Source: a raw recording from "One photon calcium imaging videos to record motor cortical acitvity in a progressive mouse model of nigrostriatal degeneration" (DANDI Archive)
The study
The authors image primary motor cortex (M1) repeatedly in freely moving MitoPark mice, which progressively lose nigrostriatal dopamine neurons, and in controls, during a reach-to-grasp task. They ask how cortical activity and skilled movement change as striatal dopamine declines.

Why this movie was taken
It is one of many sessions collected for comparison across genotypes and ages; nobody chose it for its content. Control mouse ncb2691, 14-week age point. Virally delivered CaMKII-GCaMP6f, brighter when calcium rises as a neuron fires, labels excitatory neurons; the cells are listed as layer 5 corticospinal. A head-mounted one-photon microscope views M1 from the side through a prism lens. Left: fluorescence with out-of-focus glow; blood vessels look dark. Right: same field, local dF/F with field-wide changes removed, zeroed at each pixel's 25th percentile, from -0.5% (black) to +6.4% (white); active neurons appear as bright spots, but vessel edges can show with motion or width changes. The 59.45 s excerpt has 171 frames, each averaging 7 raw 20 Hz frames (about 0.35 s), so faster events are blurred. No motion or bleaching correction was applied here. Scale and reach times are not given; orientation may be rotated or mirrored.

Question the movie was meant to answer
Which M1 neurons change their calcium signal during the session, when, and where in the field?

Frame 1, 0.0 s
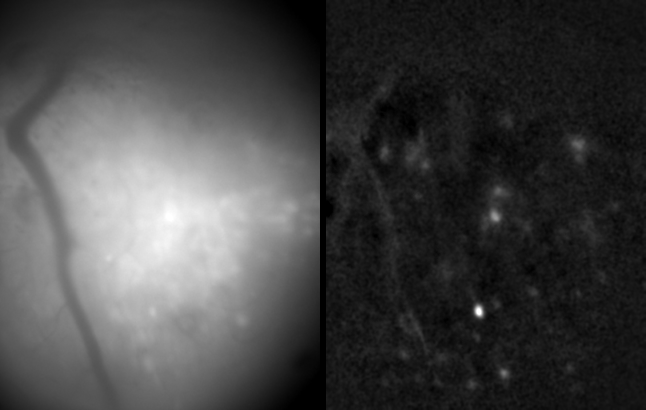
Layer 5 corticospinal neurons carry motor cortex output to the spinal cord. They integrate input from other cortical layers, sensory areas and the thalamus, which relays basal ganglia output, so striatal dopamine loss can reach them indirectly. In this control mouse the nigrostriatal supply should be intact, making the session a reference for normal activity. When a neuron fires, calcium enters through voltage-gated channels and GCaMP6f brightens. Known decay takes hundreds of milliseconds, so each frame reports recent bursts rather than single spikes.

At the start, activity is sparse: a few neurons are well above their own low baselines while most of the labelled population is quiet. The strongest is a compact, soma-sized source in the lower half of the field, also visible in raw fluorescence. A second active cell lies in the brightest labelled tissue, with a weaker neighbour beside it. Dimmer, broader signals near the bend of the large vessel and on the far side of the field are probably deeper or out-of-focus cells, or overlapping neurites. The faint lines along the vessel probably reflect motion or width change, not firing. Without reach times, I cannot say whether these neurons are movement-related, and one frame cannot show whether they are rising or decaying.

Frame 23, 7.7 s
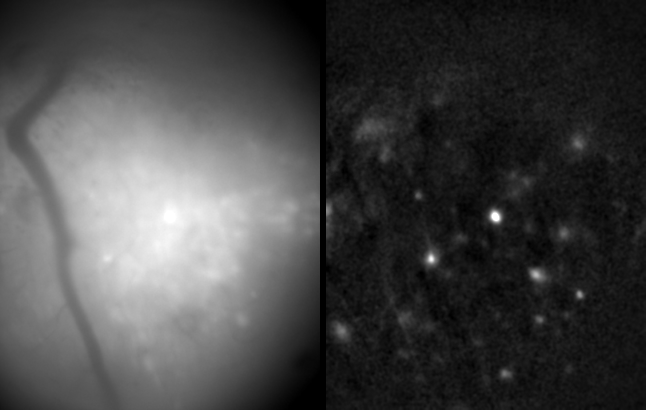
One corticospinal neuron fires persistently while a small group of others fires together in brief waves. The cell in the brightest labelled tissue, modest at the start, climbs by 1.4 s and stays strong in every sampled frame to 7.7 s. GCaMP6f decays too quickly for one burst to explain this, so the neuron probably keeps firing or bursts repeatedly; the display saturates, hiding its peaks. The lower cell follows the opposite course: it holds to 1.4 s, falls to about half by 3 s, and is near baseline by 5.2 s, as expected once firing stops and calcium is pumped out.

The group includes a compact cell between the persistent cell and the vessel, several central cells and a pair in the lower field. It appears at 1.8 s, peaks at 2.8 s, fades by 5.2 s and returns in one step at 5.9 s. The same cells brightening in the same places suggests shared input to an ensemble, perhaps during repeated movement; the tissue shifts too little to account for it. Other cells act separately: a lower far-side cell bursts near 1.4 and 5.6 s, and by 7.7 s, with the ensemble faded, one cell toward the vessel and one on the far side are prominent.

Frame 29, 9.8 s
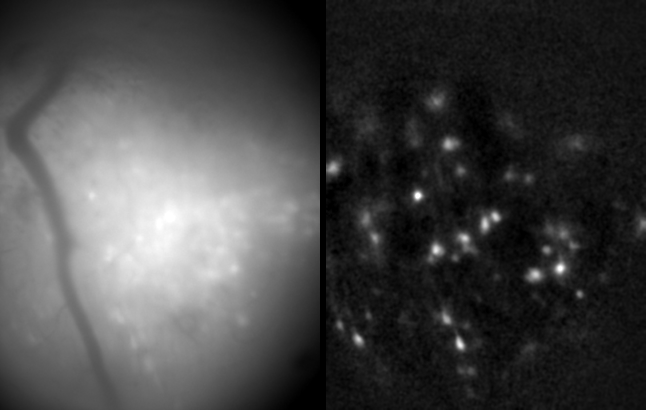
The ensemble that flickered at 2.8 and 5.9 s is recruited again, this time more strongly and with more partners. Recruitment is staggered over more than a second, with steps near 8.7 and 9.8 s. The persistent cell's neighbour begins rising at 8.4 s, and by 8.7–9.1 s the compact cell nearer the vessel and several in the lower field, including the pair, have joined. Another on the far side strengthens at 9.4–9.8 s. Meanwhile the persistent cell weakens after 8.0 s, also losing prominence in raw fluorescence, so its firing has probably slowed. One far-side cell peaks around 8.4–8.7 s and then fades, showing that the ensemble changes membership as it grows.

Shared excitatory input from thalamus, upper layers or premotor cortex probably recruits these cells, with local inhibition perhaps limiting others; in mouse slices, premotor axons excite M1 corticospinal neurons directly and also recruit potent feedforward inhibition [PMC12889655]. A movement could be responsible, but its timing is unknown. The large vessel stays nearly fixed and several new sources appear in raw fluorescence, arguing against motion as the main cause.

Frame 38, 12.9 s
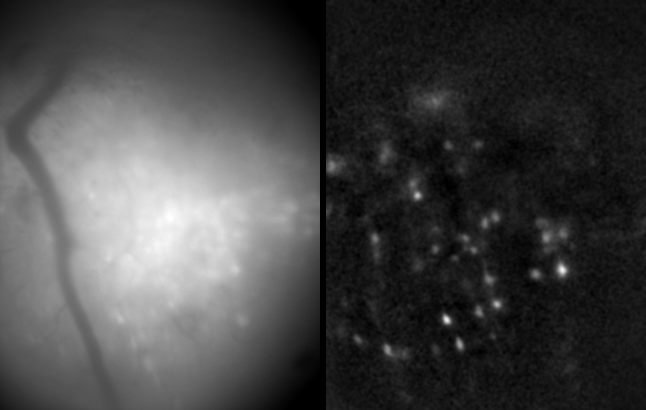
The co-active ensemble holds for about two seconds, then fades together while other corticospinal neurons take over. Through 11.9 s the central cells, the compact cell nearer the vessel and the lower pair stay bright. Their signal also climbs again near 10.8 and 11.5 s, so renewed firing, not slow calcium decay, sustains it. By 12.6 s most central cells have dimmed, and by 12.9 s they are weaker still; several also lose prominence in raw fluorescence. Recruitment was staggered, but this decline is more synchronous, suggesting loss of shared excitation or increased local inhibition.

The handover is selective. A far-side cell weakens by 11.2 s and recovers at 12.6–12.9 s, just as cells that had been quiet brighten between the central group and the lower pair; one of them is the lower cell that led the opening seconds. The upper cell of the pair strengthens at 10.8–11.9 s with a thin process reaching from it, probably an apical dendrite, which this side view could capture. Its fixed position and independent time course make motion a less likely source of those elongated lower signals.

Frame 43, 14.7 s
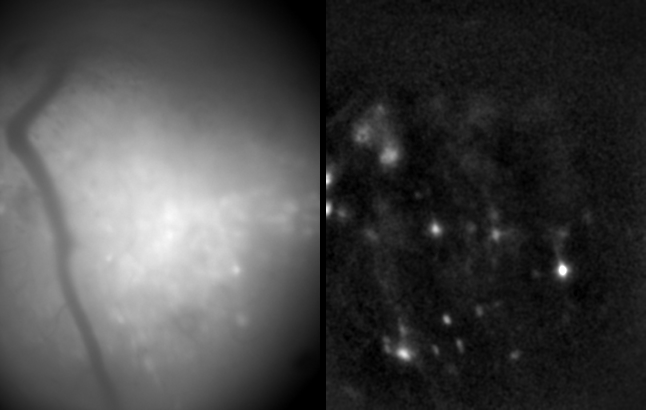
Activity passes to another set of corticospinal neurons, now concentrated toward the large vessel and across it. The small cells that brightened between the central group and lower pair at 12.9 s mostly fade by 14.0 s, so their turn was brief. Meanwhile, signal beside the vessel bend builds from 13.3 s and persists, as do compact sources beyond the vessel at the field edge; one also stands out in raw fluorescence, supporting real firing. The bend signal is broad and mottled, probably several overlapping or defocused cells, although a faint vessel-edge line at 14.7 s allows a small contribution from motion or width change.

Neighbours follow separate courses: in the lower field near the vessel, one cell dims as the adjacent one strengthens. One central cell climbs steadily from 13.3 s, and a second, in the brightest tissue just below the cell that dominated the opening seconds, begins a slower climb at about 14.0 s. The far-side cell stays bright throughout, probably through continued firing. Different inputs or local inhibition could produce this selective turnover.

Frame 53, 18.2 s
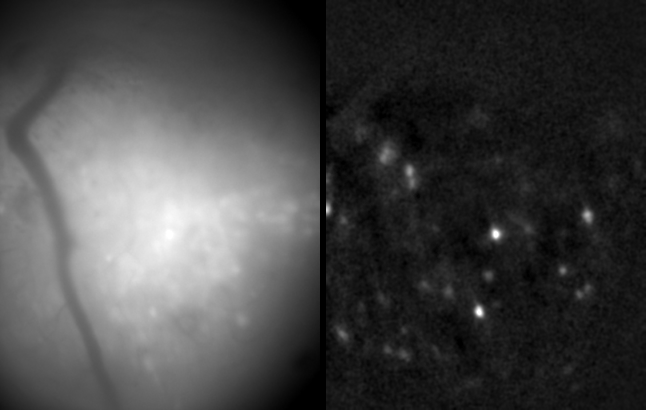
Firing concentrates in two corticospinal neurons as much of the previous ensemble goes quiet. A cell in the brightest labelled tissue, lying directly below the persistent cell of the opening seconds and distinct from it, keeps climbing from 14.7 s, reaches display maximum by about 16.4 s, and remains strong at 18.2 s. It also stands out in raw fluorescence. This gradual rise over more than two seconds fits sustained or accelerating firing better than a single burst. The lower cell that led the opening seconds brightens at 15.4–15.7 s, sags by 17.1 s, then recovers to a new high, indicating two separate episodes.

Thin processes reach from both somata in nearly the same direction while they are active, probably apical dendrites filling with calcium as spikes back-propagate or dendritic channels open.

Meanwhile, the far-side cell declines gradually, and the central cell that had climbed fades by 16.4 s, probably as their drive wanes. Vessel-edge lines at 16.4–17.5 s indicate motion or width change, but a new pair beside the bend strengthens as those lines recede, favouring firing.

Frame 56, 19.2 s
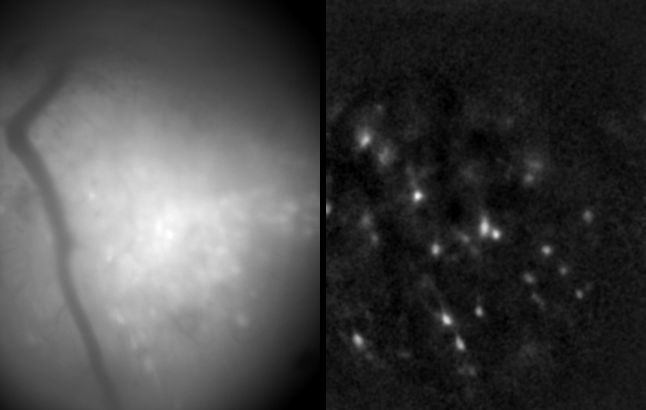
The recurrent corticospinal ensemble is recruited almost together, ending the phase dominated by two cells. Those two have begun to weaken at 18.5 s, before the group appears, and keep dimming through 19.2 s; the lower one falls faster and also fades in raw fluorescence. This gradual loss fits slowed firing and calcium clearance.

Between 18.5 and 18.9 s, the dominant central cell's immediate neighbour, the lower pair, the compact cell toward the vessel and several far-side cells brighten, and most strengthen by 19.2 s. Shared excitation probably drives this step, which is faster than the staggered recruitment at 8.4–9.8 s. The lower pair and compact cell are the ones active then and at 2.8 s, and a thin process again extends from the pair's upper cell, supporting an apical dendrite and recurrent ensemble membership.

Recruitment remains selective: near the bend, a pair active at 17.8 s fades while the compact cell just below it brightens sharply, also in raw fluorescence, and another cell beside the bend rises with it. With the vessel nearly fixed, motion is an unlikely main cause; a movement link remains untested.

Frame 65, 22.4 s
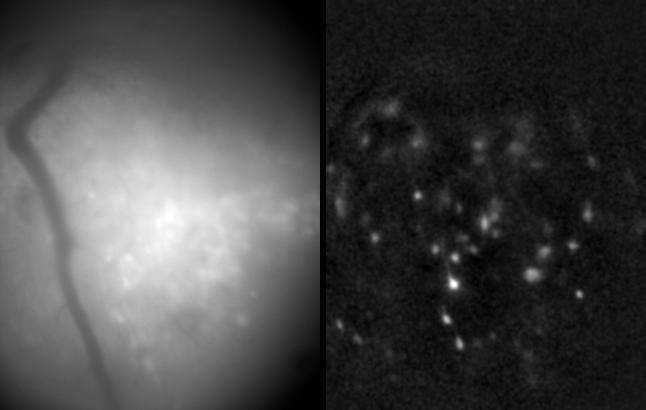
The co-active corticospinal ensemble pulses repeatedly and then changes membership. Most of its cells hold through 19.6 s, dim together at 20.3 s and rebound at once at 20.6 s; after a shallower sag, the lower pair, the compact cell toward the vessel and a small central cluster reach a stronger peak at 21.7 s, before several weaken by 22.4 s. Pulses about one second apart suggest rapidly repeated shared drive. Wispy signals near the vessel at 20.3 s mean a brief tissue or focus shift may exaggerate that dip.

One neuron above the lower pair, separate from the cell with two episodes before 18.2 s, follows its own course. It brightens at 20.3 s with a thin process, sags through 21.7 s, then reaches display maximum at 22.4 s and stands out in raw fluorescence, suggesting renewed bursting. On the far side, one cell peaks around 21.0–21.7 s, while a broader source strengthens through 22.4 s, probably overlapping or defocused cells. The new diffuse arc near the bend is ambiguous: deeper activity or motion could produce it.

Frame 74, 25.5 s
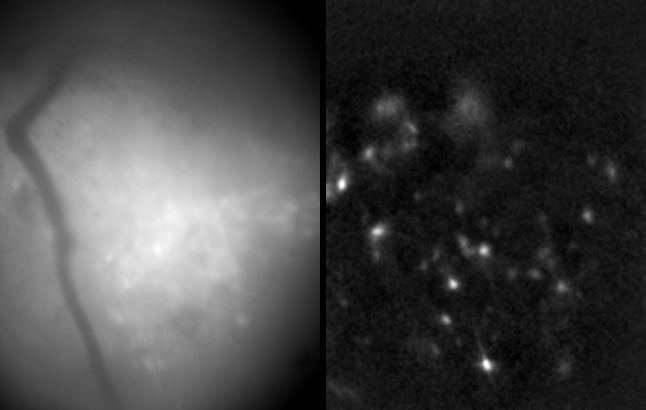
The recurrent corticospinal ensemble fires in another wave, then gives way to a different set of neurons. After a dip at 23.1 s, the small central cluster and lower pair recover by 23.8 s, probably through renewed shared drive. Most of these cells fade by 25.2 s. The neuron above the pair stays near display maximum from 22.4 to 25.2 s before weakening, so it probably kept firing through the ensemble's fluctuations. A far-side cell peaks earlier, at 23.1–23.8 s, then declines.

The replacement is quick. A cell below the lower pair appears at 25.2 s and saturates by 25.5 s, with a thin process, probably its apical dendrite. Because the pair's upper cell stays in place, this is a new source, not a shifted one. A central neuron also strengthens and stands out in raw fluorescence, as does a cell beyond the vessel that is modest at 23.1 s and rises further at 24.5 and 25.5 s. The elongated signal on the vessel margin is less certain, since vessel motion or width change appears at 24.5 s; the diffuse patches near the bend are probably defocused activity.

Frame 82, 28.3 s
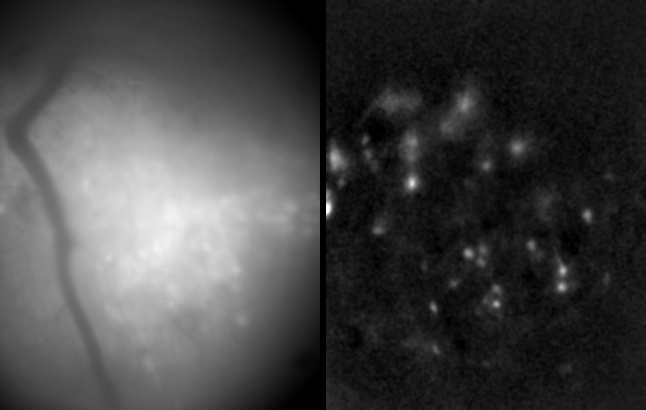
Corticospinal activity narrows to a few strongly firing neurons, then spreads to a new, mostly moderate ensemble. The central cell peaks at 25.9 s and declines. The cell below the lower pair, still strong then, loses more than half its signal by 26.6 s and keeps fading, as expected if firing stops and calcium is cleared over about a second.

Meanwhile, a far-side neuron climbs to display maximum and stays there from 26.6 to 27.3 s, so it probably fires throughout; the thin process above it at 26.6 s is probably its apical dendrite. An elongated source nearer the vessel peaks at 26.9 s as the adjacent upper cell of the lower pair fades. Other somata stay fixed, favouring a handover over tissue shift.

By 28.0 s a central neighbour, a small lower cluster, a second far-side cell directly above the first and a bright cell below the bend are active together, probably through shared excitation. The second far-side cell is the one that stayed bright around 14.7 s. Vessel-edge lines at 27.3–28.0 s indicate some motion or width change, but the new compact sources persist after those lines recede, and the cell below the bend is also visible in raw fluorescence.

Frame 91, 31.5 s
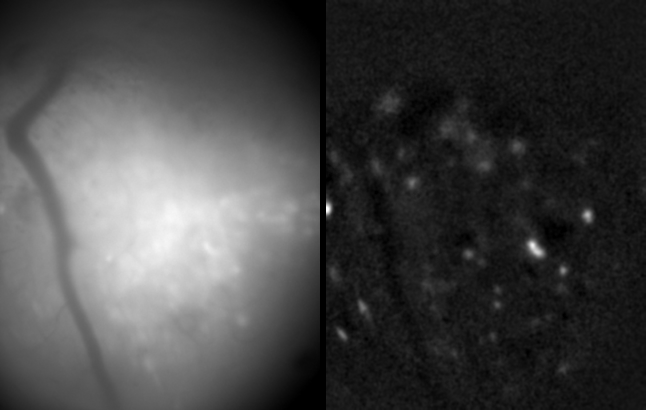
The moderate ensemble breaks up and firing concentrates in a few corticospinal neurons. The cells near the bend strengthen briefly at 28.7 s and decline by 30.1 s, while the small lower cluster fades by 29.4 s. On the far side, the upper of the two stacked cells saturates at 29.4 s as its partner drops out, so even adjacent neurons receive or use their input differently.

By 30.1 s a source at the far-side edge of the brightest tissue reaches display maximum and stays there through 31.5 s, also standing out in raw fluorescence, probably through sustained firing. It becomes two-lobed, and the newer lobe matches a modest cell seen at 28.3 s, so two neighbours probably fire in succession. A farther cell rises alongside and persists.

The central and lower clusters recover partly at 30.8 s, then dim, suggesting a weaker wave of shared drive. The streaks beyond the vessel at 31.5 s are uncertain because the vessel itself darkens then, indicating motion or width change.

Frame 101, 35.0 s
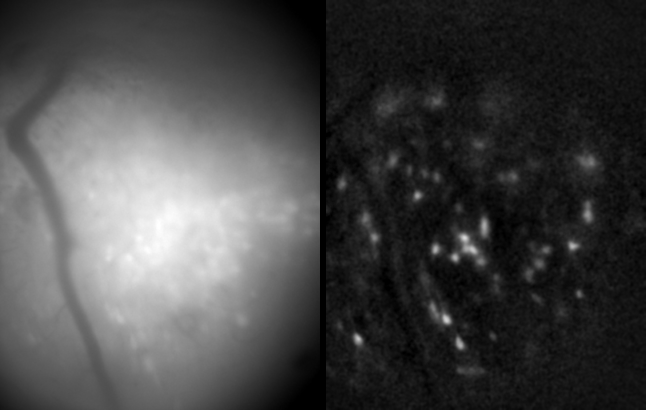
The recurrent corticospinal ensemble re-forms in pulses after the dominant far-side neurons quiet. The two-lobed source falls well below its peak by 32.2 s and keeps dimming, also losing raw prominence, as calcium clears. The central cluster stirs weakly at 31.8 s, then strengthens at 32.9–33.2 s with the compact cell toward the vessel and the lower pair. All dim by 33.9 s and return more strongly at 35.0 s, when many also stand out in raw fluorescence. Intervals of about one and then two seconds resemble those after 19.2 s and suggest pulsed shared excitation, perhaps during repeated movement.

Vessel-edge lines accompany these waves. Sideways tissue shift is too small to produce more than a minor part of the signal, though focus change is not excluded. Nor does the whole field follow the waves: a lower far-side cell peaks at 33.9–34.3 s, during the dip, while cells toward the bend also hold. The upright source beside the cluster persists and lengthens, probably soma plus apical dendrite, though stacked neighbours are possible.

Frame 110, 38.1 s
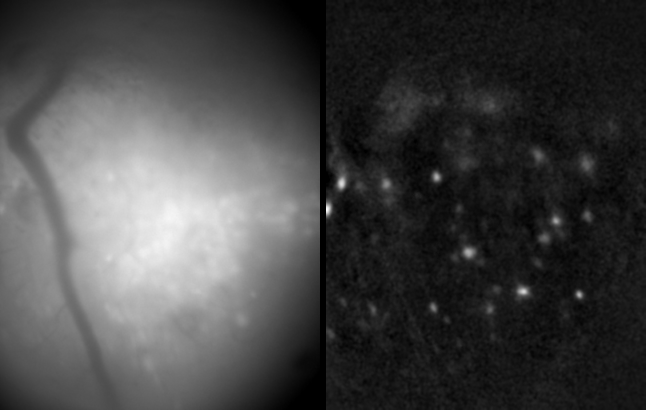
The second ensemble wave peaks and collapses, and firing passes to a few scattered corticospinal neurons. The central cluster and lower cells stay strong through 36.0 s, dim by 37.1 s and have mostly gone by 37.8 s, probably as shared drive falls and calcium clears. By 38.1 s, about two seconds after the peak, the ensemble has not re-formed, so the earlier spacing of one to two seconds is not a steady rhythm.

Cells leave separately. In the lower field, a neighbour beside the pair's upper cell, the elongated source last strong at 26.9 s, joins weakly at 35.0 s and peaks at 36.0–36.4 s as that cell weakens. A neuron between the bend and cluster jumps to display maximum at 36.4 s, stays there at 37.1 s and shows in raw fluorescence, probably a strong burst, then declines. A far-side cell follows much the same course.

By 37.8 s one neuron within the cluster stands out as its neighbours fade, and another below it strengthens. Two sources beyond the vessel saturate by 38.1 s; the one cut off by the field edge is less certain, although raw fluorescence shows it. Vessel-edge lines have faded, favouring real firing.

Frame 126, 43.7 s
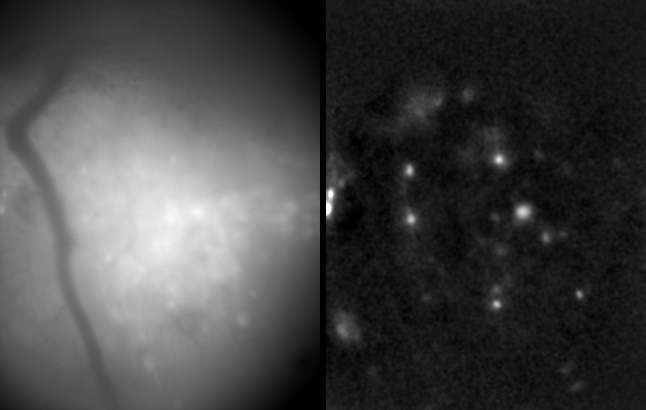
The corticospinal population falls nearly quiet, flickers once as an ensemble, then reactivates with different neurons. Most cells active at 38.1 s have dimmed by 39.2 s, as expected when shared drive drops and calcium clears. One far-side neuron instead climbs from modest signal to display maximum over about a second, holds through 39.9 s and shows in raw fluorescence. It probably fires a sustained burst, then fades gradually. A broad source near the bend, probably several defocused cells, also declines by 40.9 s, when few cells remain lit; one of them, low on the far side, peaks alone near 40.6 s.

At 41.6 s the recurrent ensemble returns weakly and briefly: the central cluster, the compact cell toward the vessel and the lower pair step up together, then decay by 42.7 s. A darkening of the vessel coincides, so some motion is likely. The opening persistent cell, in the brightest tissue, fires at 42.7 s and dims as a nearby cell becomes prominent at 43.7 s, also in raw fluorescence. Alongside it, two cells toward the vessel, another central cell and a lower one are now active, probably through renewed shared excitation. The source cut off by the field edge persists throughout: continued firing is possible, but a small shift there could contribute.

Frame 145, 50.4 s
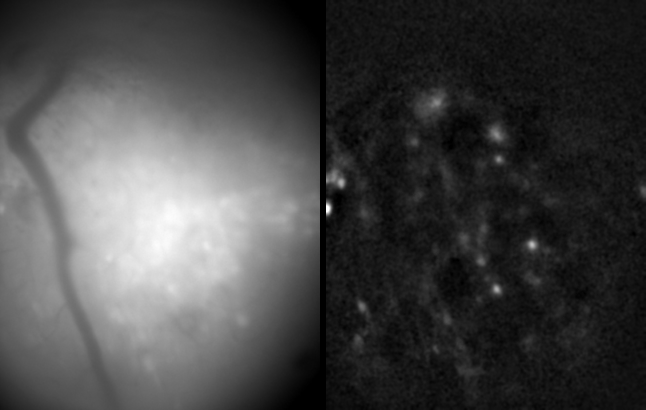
The corticospinal population turns over cell by cell, with about a dozen sources active at any moment and no ensemble wave until a faint one at the end. The prominent cell near the opening persistent one dips at 44.8 s, recovers at 45.5–45.8 s and has largely faded by 48.3 s, so it probably bursts twice. Of the two cells toward the vessel, one fades early, while the other peaks at 45.5 s and stays strong through 45.8 s. A central cell peaks just afterwards, at 46.2 s.

At 46.9 s many small sources are visible together, but they are no more numerous than a second before, and the recurrent ensemble is nearly silent. The lower strong cell gives way to one just above it, which peaks at 49.0–49.3 s and shows in raw fluorescence. The oblique chain leading from it then could be dendrite or neighbouring cells.

A broad source level with the bend and the cell below it re-strengthen by 49.3 s, then dim. At 50.0–50.4 s the central cell last strong at 46.2 s returns, so individual cells recur without the ensemble. The ensemble itself stirs only weakly at 50.4 s, when wispy streaks suggest some motion.

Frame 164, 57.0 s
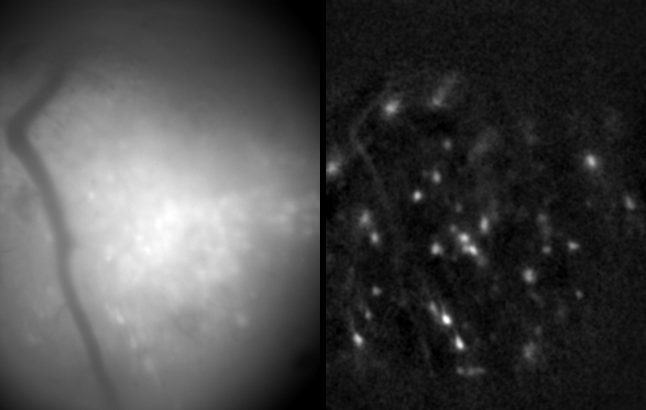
The recurrent corticospinal ensemble returns in two waves after a phase of a few cells level with the vessel bend. At 51.4 s those cells lead while the center is nearly quiet. One compact cell among them probably bursts twice, near 51.8 and 54.2 s, and is slow to fade, so it outlasts the first wave. The source cut off by the field edge finally dims by 53.9 s.

Many small sources appear at 52.5 s, when the vessel darkens and motion probably contributes, and strengthen to a peak near 53.5 s. They remain at 53.9 s without that artifact, favoring firing. Most drop by 54.9 s, while a far-side neuron and its neighbour peak near 55.3 s out of step with the rest. The central cluster, the compact cell toward the vessel and the lower pair then re-form at 56.0 s and strengthen by 57.0 s, when the cluster and pair also show in raw fluorescence. The same cells returning in the same places supports a loosely stable core with shared excitatory input, joined by changing partners. The faint vessel-edge line at 57.0 s is too weak to explain this; a reach remains possible but untested.

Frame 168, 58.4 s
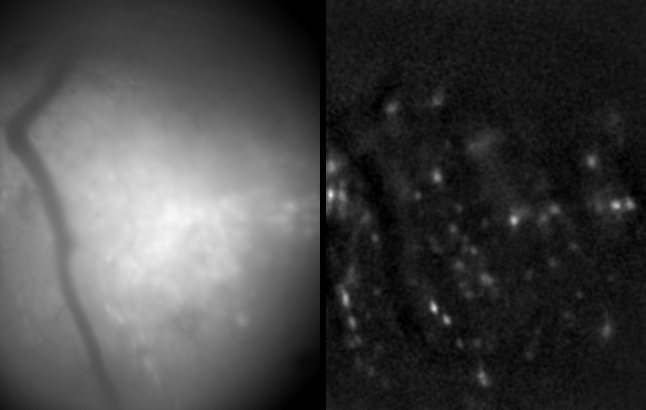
The recurrent corticospinal ensemble's second wave decays, and firing passes to scattered neurons. The central cluster weakens from 57.4 s and is faint by 58.4 s, a decline over about a second that fits falling shared drive plus calcium clearance. One cell between the cluster and the bend peaks during this decline, so the loss is selective.

In the lower field, the pair's lower cell fades first. A neighbour just above the upper cell climbs at 57.4 s, leads at 57.7 s, then dims. This resembles the handover at 36.0–36.4 s, but the same neighbour also fired at 26.9 s with no ensemble wave and stayed faint through most earlier waves, so a fixed firing order is unlikely; it is better read as an occasional partner.

A neuron on the far side of the cluster appears at 57.7 s and stays strong from 58.1 s, while two adjacent cells near the far edge brighten, one also visible in raw fluorescence. Sources beyond the vessel strengthen too, but the vessel darkens by 58.1–58.4 s, so motion or width change may contribute to the new cluster at the field edge.

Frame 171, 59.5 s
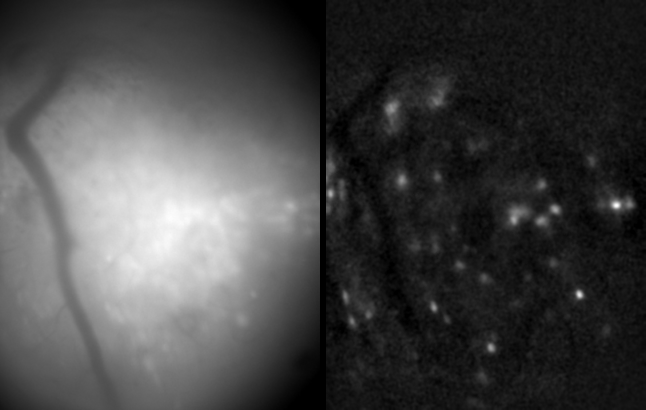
Corticospinal firing gathers in a small group of neighbours on the far side of the central cluster while the last wave's remnants fade. The neuron leading there at 58.4 s gains an adjacent active source and a stronger cell beyond it by 58.8 s, another by 59.1 s and a fourth partner by 59.5 s. Shared local input or recurrent excitation could produce this staggered recruitment.

Elsewhere, activity turns over cell by cell. In the lower field, one source dims as a neighbour just above it appears at 59.1 s, and a separate far-side neuron rises sharply to become one of the strongest by 59.5 s, also visible in raw fluorescence. Of the two far-edge cells, one stays strong, probably through continued firing, as its partner dims. A compact cell beside the vessel peaks at 59.1 s.

Broad signals near the bend strengthen as the vessel darkens, so motion or width change may contribute. The excerpt ends with new partners active, and any link to reaching remains untested.

